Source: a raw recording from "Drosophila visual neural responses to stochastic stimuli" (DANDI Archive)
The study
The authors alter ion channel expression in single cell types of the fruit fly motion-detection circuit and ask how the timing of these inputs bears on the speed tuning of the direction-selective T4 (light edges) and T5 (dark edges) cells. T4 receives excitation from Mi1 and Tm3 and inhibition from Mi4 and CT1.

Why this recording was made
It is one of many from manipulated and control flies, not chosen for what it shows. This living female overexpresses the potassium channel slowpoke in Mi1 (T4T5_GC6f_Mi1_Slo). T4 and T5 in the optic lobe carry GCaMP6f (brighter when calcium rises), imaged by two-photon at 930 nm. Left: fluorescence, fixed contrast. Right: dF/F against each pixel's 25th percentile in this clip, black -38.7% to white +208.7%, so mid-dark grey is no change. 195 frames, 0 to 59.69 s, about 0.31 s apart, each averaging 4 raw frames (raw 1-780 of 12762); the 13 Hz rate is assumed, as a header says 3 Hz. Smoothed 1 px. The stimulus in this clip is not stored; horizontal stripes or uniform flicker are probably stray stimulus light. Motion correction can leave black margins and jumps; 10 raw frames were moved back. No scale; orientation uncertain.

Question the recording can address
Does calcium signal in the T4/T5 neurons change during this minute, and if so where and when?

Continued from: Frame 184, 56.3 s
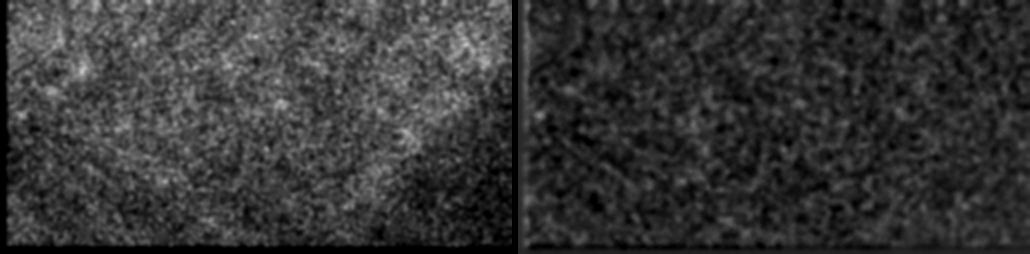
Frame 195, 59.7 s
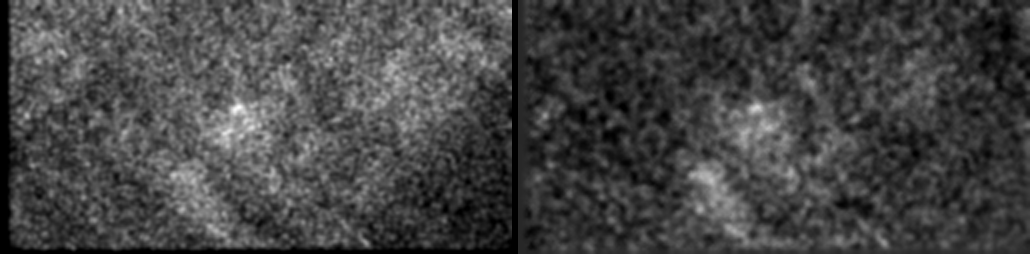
A new wave of T4/T5 calcium begins just before the clip ends and follows the start of the first one. At 59.1 s a compact patch lights at the foot of the oblique border, a different place from the weak rises of 44.3 and 45.5 s. At 59.4 s it grows into a bright cluster, with local dF/F of about 80%, and by 59.7 s the activity has moved into mid-neuropil as a patch with an elongated band beside it. These three frames best match 11.1, 11.4 and 11.7 s in that order, though they are weaker and more diffuse.

The same arbors therefore light in the same sequence again, as expected if a stimulus is once more crossing the map in the first direction. In several other flies, signal also rises in the last second or two of the clip. The end patch and border remain close to their places; the border softens at 59.7 s, so a slight change of focus may contribute but does not explain the ordered advance.

The recording stops before the wave can be followed to the far side. Over the minute, T4/T5 calcium rises in brief waves, but without stimulus timing and matched responses in control flies it cannot reveal an effect of Mi1 slowpoke.

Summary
T4 and T5 compute the direction of moving light and dark edges, and GCaMP6f reports calcium in both. Slowpoke in Mi1 probably shortens one excitatory input to T4, but Mi1 is unlabelled and T4 and T5 cannot be separated here.

The population rests near baseline between brief responses. After a diffuse rise in the first 3 s, a bright front starts at the foot of the oblique border at 11.1 s and crosses to the opposite side by 13.2 s. A weaker wave takes the same direction at 23.1–24.9 s. From 32.9 to 35.4 s a strong wave runs the other way, lighting similar arbors in reverse order. A third strong response opens with a small ring at 46.5 s, peaks at 47.1 s and spreads both ways. A wave like the start of the first begins at 59.1 s. These are probably calcium responses to moving stimuli crossing the retinotopic map, because landmarks stay nearly in place and other flies, including controls, respond at similar times.

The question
Yes, GCaMP6f signal changes during this minute, and calcium is the best explanation. The rises are local and travel: from the oblique border outward at 11.1–13.2, 23.1–24.9 and 59.1–59.7 s, inward at 32.9–35.4 s, and from mid-neuropil at 46.2–48.3 s. At 11.4 s arbors at the border foot reach about 190% dF/F while the end patches are close to no change, so the drive is local. The oblique border usually stays within about 2% of the field width of its place during the waves, which does not fit a large movement. Frames at 11.7, 34.8 and 35.1 s were shifted by the correction, so their fine shapes are less certain.

The stimulus is not stored, so moving edges are inferred. Nothing here tests Mi1 slowpoke, since speed, contrast and polarity are unknown and T5 shares the reporter.

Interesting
1. The wave reverses between 11–13 and 33–35 s, and activity in several other flies runs in roughly opposite directions in the same two periods. Opposite visual motion is the likely cause, and I am fairly confident. Motion tied to the stimulus, such as a startle, could still add to it. The stimulus log, a calcium-insensitive red marker and video of the fly would test this.

2. Similar arbors light in both directions, although opposite directions should drive different T4/T5 subtypes in different lobula plate layers. The layers may lie too close to resolve here, or the view may include dendrites. My confidence is low. Layer-resolved imaging or subtype-specific GCaMP would decide.

3. Neuropil just inside the oblique border rises weakly near 14.5, 37.2, 44.3 and 45.5 s, without a clear front. One group of columns may receive weak drive, visual or spontaneous. My confidence is low, because no sharp arbors appear. Local stimuli, darkness and T4- or T5-only GCaMP would test it.

